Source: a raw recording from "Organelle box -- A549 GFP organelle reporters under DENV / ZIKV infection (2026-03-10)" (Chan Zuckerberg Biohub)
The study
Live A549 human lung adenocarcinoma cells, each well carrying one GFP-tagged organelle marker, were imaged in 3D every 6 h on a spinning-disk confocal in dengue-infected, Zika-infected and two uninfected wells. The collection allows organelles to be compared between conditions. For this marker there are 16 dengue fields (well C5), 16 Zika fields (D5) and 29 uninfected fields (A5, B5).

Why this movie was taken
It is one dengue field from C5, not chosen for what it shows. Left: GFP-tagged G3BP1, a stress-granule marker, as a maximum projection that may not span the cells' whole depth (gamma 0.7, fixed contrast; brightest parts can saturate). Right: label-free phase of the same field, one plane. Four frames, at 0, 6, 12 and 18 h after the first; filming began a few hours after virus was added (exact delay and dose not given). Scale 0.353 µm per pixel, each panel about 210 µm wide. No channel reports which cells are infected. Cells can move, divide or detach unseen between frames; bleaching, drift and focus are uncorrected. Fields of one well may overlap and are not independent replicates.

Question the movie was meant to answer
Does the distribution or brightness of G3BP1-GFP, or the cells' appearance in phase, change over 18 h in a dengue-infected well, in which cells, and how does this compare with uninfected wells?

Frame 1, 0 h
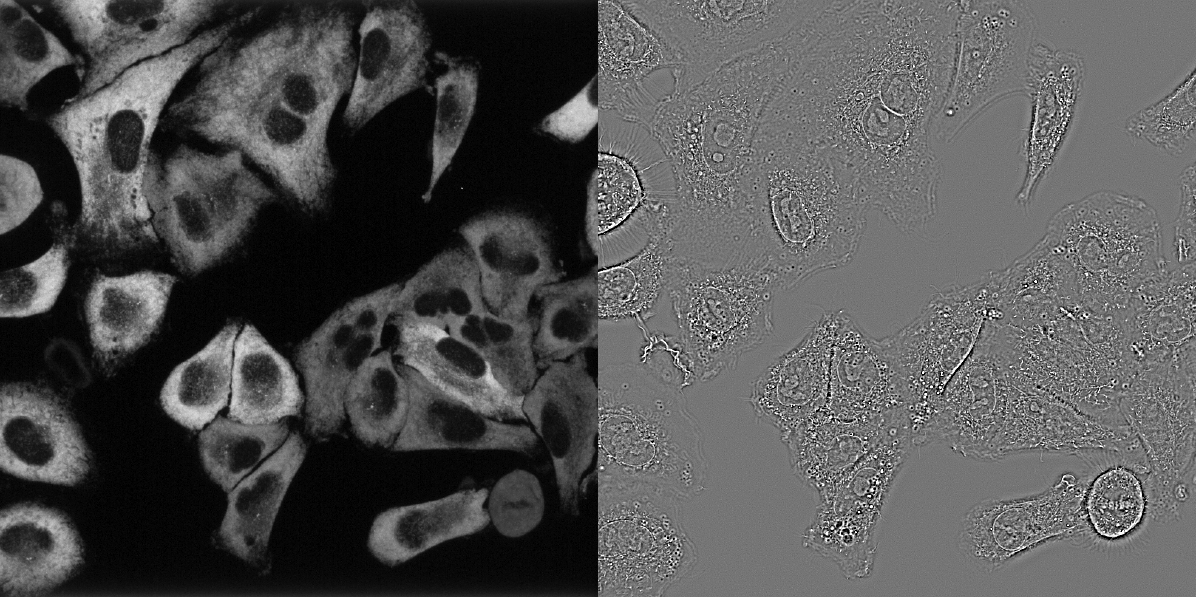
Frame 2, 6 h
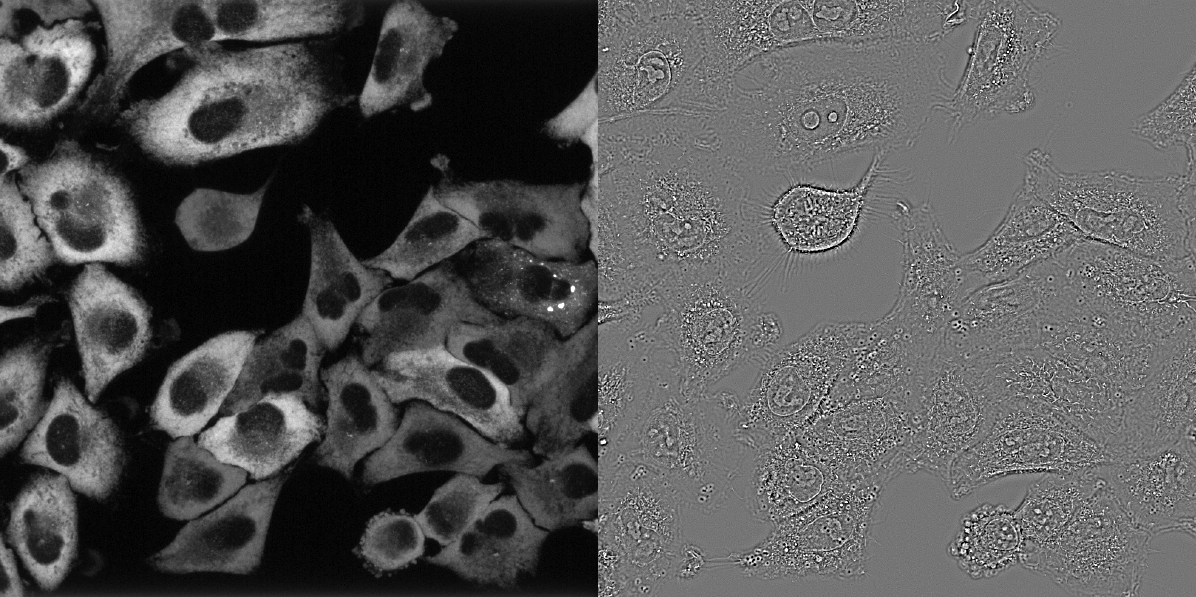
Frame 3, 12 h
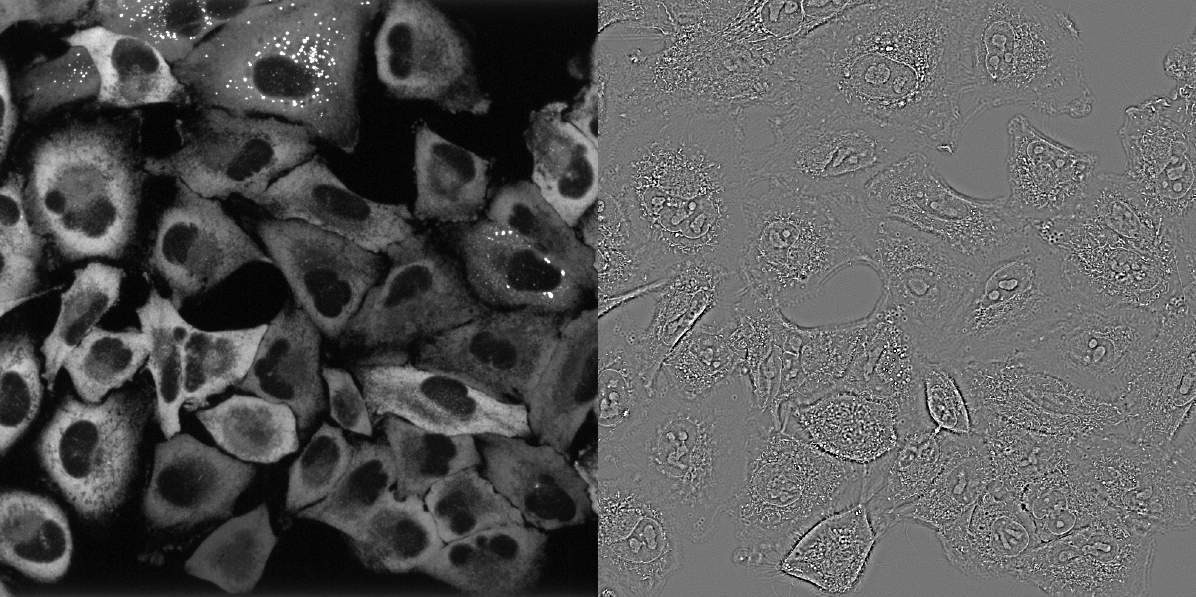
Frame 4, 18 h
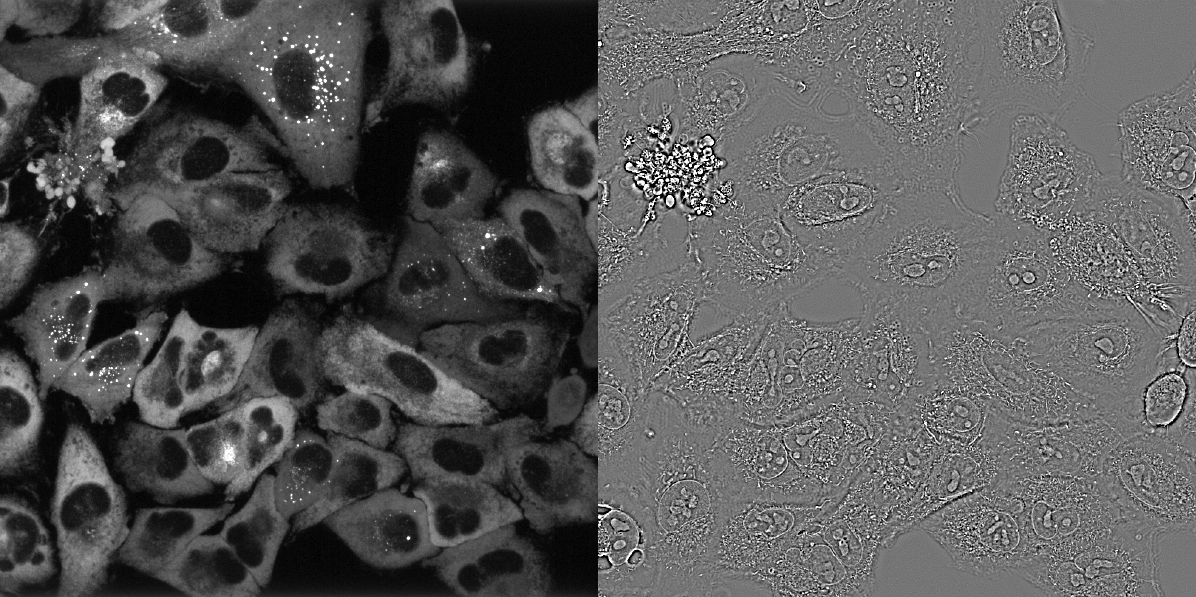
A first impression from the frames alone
G3BP1 takes two largely separate forms: scattered bodies with depleted cytosol, or one juxtanuclear patch with cytosol still bright. Seen: cells with scattered round bodies have dim diffuse G3BP1, and the clearest (large upper cell, first responder at 18 h) have fairly smooth oval nuclei. The brightest patch cells at 18 h keep bright cytosol, have lobed or ring-like nuclei and carry few scattered bodies. The left-hand responder is a possible intermediate, because many of its bodies cluster beside an indented nucleus. Known from other work: dengue can suppress stress granules and builds a perinuclear replication compartment, while RNase L or PKR activation drives condensation. Inference: the forms could be alternative outcomes, cells that sense viral RNA and cells where the replication compartment recruits G3BP1 without a granule response. If so, G3BP1 pattern could sort infected cells by outcome. Few cells and one field support this, and the forms could also be stages of one process.

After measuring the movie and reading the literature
Two G3BP1 patterns are not exclusive cell fates
In virus-treated wells the stress-granule protein G3BP1 gathers as scattered dots or as one clump beside the nucleus; 2 of 6 dengue-well cells that I followed seem to go from dots to a clump and 2 Zika-well cells show both at once, so the patterns are not strictly separate, but why each forms is untested.

The tests that would decide cause are missing: no infection, dsRNA or pathway readout exists, frames are 6 h apart, and my co-occurrence test was not decisive because patches could not be scored specifically.

What is seen: in this dengue well G3BP1-GFP, normally diffuse, gathers in some cells as sharp scattered bodies and in others as one ragged juxtanuclear clump. At 18 h five or more bodies occur in 11/97 dengue-well and 8/26 Zika-well cells, against 0/57 uninfected. The patch is less secure: my ratio fires in 26/57 uninfected cells at 1.5; only above the control maximum is it virus-well only (6/97 dengue, 6/26 Zika), at a threshold chosen afterwards.

The traits attached to the two forms do not hold as classes. Cytosol is not depleted in body cells (0.297, against 0.293 patch-scored and 0.278 neither), although the large upper cell falls from 0.496 to 0.274. Lobed nuclei accompany bodies elsewhere and occur in uninfected cells.

Are the forms alternative outcomes? Not strictly. Of six dengue-well body cells measured at 12 and 18 h, two, an adjoining pair in DENV_15, lose most bodies (11 and 16 to 3 each) and hold a saturated juxtanuclear clump. Their identity rests on nuclear shape and neighbours. Two Zika-well cells hold both forms at once. But two other dengue cells lose bodies without a strong patch, two show no passage, none of three Zika cells ends as patch only, and 0 of 4 named main-field patch cells had visible bodies at 12 h. At the strict cut 0 of 6 dengue patch cells carry five bodies, which chance would give about half the time. So exclusivity is contradicted in a few cells, a bias toward one form is not excluded, and a general body-to-patch sequence is not supported. I favour two overlapping processes (40%) over linked stages (30%), alternative outcomes (20%) or an ordinary perinuclear signal (10%).

Maximum projection can stack bodies at different heights into an apparent clump, and saturation merges close ones; neither is excluded for individual patches. Uninfected fields were scored only at 18 h, and one has 905 saturated pixels at 0 h that I did not identify.

The nearest paper opened, PMC6613768, already shows G3BP1 at dsRNA sites in Zika infection, and PMC5225315 cites sporadic, oscillating dengue granules. What remains possibly new is the passage in one pair of live cells. Imaging every 10 minutes with a final dsRNA/NS3 stain would test it.

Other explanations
1. Alternative outcomes (first reader), 20%. For: 0 of 4 named main-field patch cells had bodies 6 h earlier; 0 of 6 strict dengue patch cells at 18 h carry >=5 bodies. Against: 2 of 6 followed dengue cells appear to pass from one form to the other, and 2 Zika cells have both. A soft version, a bias rather than exclusion, is not excluded.
2. Two overlapping processes, 40% (my favoured form). For: patches without earlier bodies, bodies that vanish without a patch, both at once. In print, G3BP1 co-localises with dsRNA in Zika infection. Untested here.
3. Linked stages, 30%. For: the DENV_15 pair. Against: 4 of 6 dengue and 3 of 3 Zika followed cells did not do it; a short body stage could be missed at 6 h sampling.
4. Patch is ordinary perinuclear signal or projection, 10%. For: score fires in 26/57 uninfected cells; controls show small juxtanuclear specks. A maximum projection can stack bodies lying at different heights over the thick juxtanuclear region, and display saturation merges tight clusters, so 'patch' could be clustered bodies in some cells. Against: the strongest patches look ragged and are accompanied by loss of the other bodies.
Bleaching and focus can change cytosol level and hide small bodies; they do not readily create bodies in infected wells only. One well per virus: well and virus are confounded.

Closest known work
Nearest: PMC6613768 (opened passages). Zika in Huh7: G3BP1 strongly co-localises with dsRNA and sediments with replication complexes; about 10% of infected cells show TIA-1 granules. Same: both G3BP1/granule forms in a flavivirus. Differs: fixed cells, Zika; no cell followed between forms. What is left as new: possible passage in one pair of live dengue-well cells.
PMC5225315 (opened passages): no eIF3B granules in dengue-infected Huh7; cites Ruggieri 2012 (not opened) for few, sporadically oscillating granules in dengue. Differs: no patch in the passages read.
PMC10830107 (opened passages): G3BP1 condenses flavivirus RNA; with SARS-CoV-2, G3BP1 is excluded from the replication organelle and eIF4A inhibition moves viral RNA to scattered condensates. Differs: other virus, reverse direction, drug.
PMC7008361 (opened passages): dsRNA makes RNase L-dependent G3BP1 bodies, and RNase L shrinks stress granules. Differs: no virus in the passages read.
PMC13497286 (opened passages): live G3BP1-GFP granules form and dissolve in SFV and MHV. Differs: other viruses.
PMC4081823 and PMC8857493 (abstract openings only): dengue RNA targets G3BP1; flavivirus uses VCP-NPL4 to dissolve granules.

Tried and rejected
Whole-frame patch detector fired on ordinary perinuclear cytosol in every movie. First script printed nothing. Patch ratio fired in 26/57 controls at >1.5; the >2.1 cut was chosen after seeing controls and is insensitive. Local-annulus score overlaps controls and its printout was cut off, as was a check's for the last uninfected frames. Body detector: 0/57 controls at 18 h, but misses small bodies (first responder 1 in a fixed circle against 7 in its whole region; Zika cells undercounted). Cell regions are nearest-seed areas around hand-placed nuclei, unblinded; some include neighbours. Not run, because the call budget ended: body scoring of uninfected cells at 0-12 h, and following every body cell rather than those picked by eye.

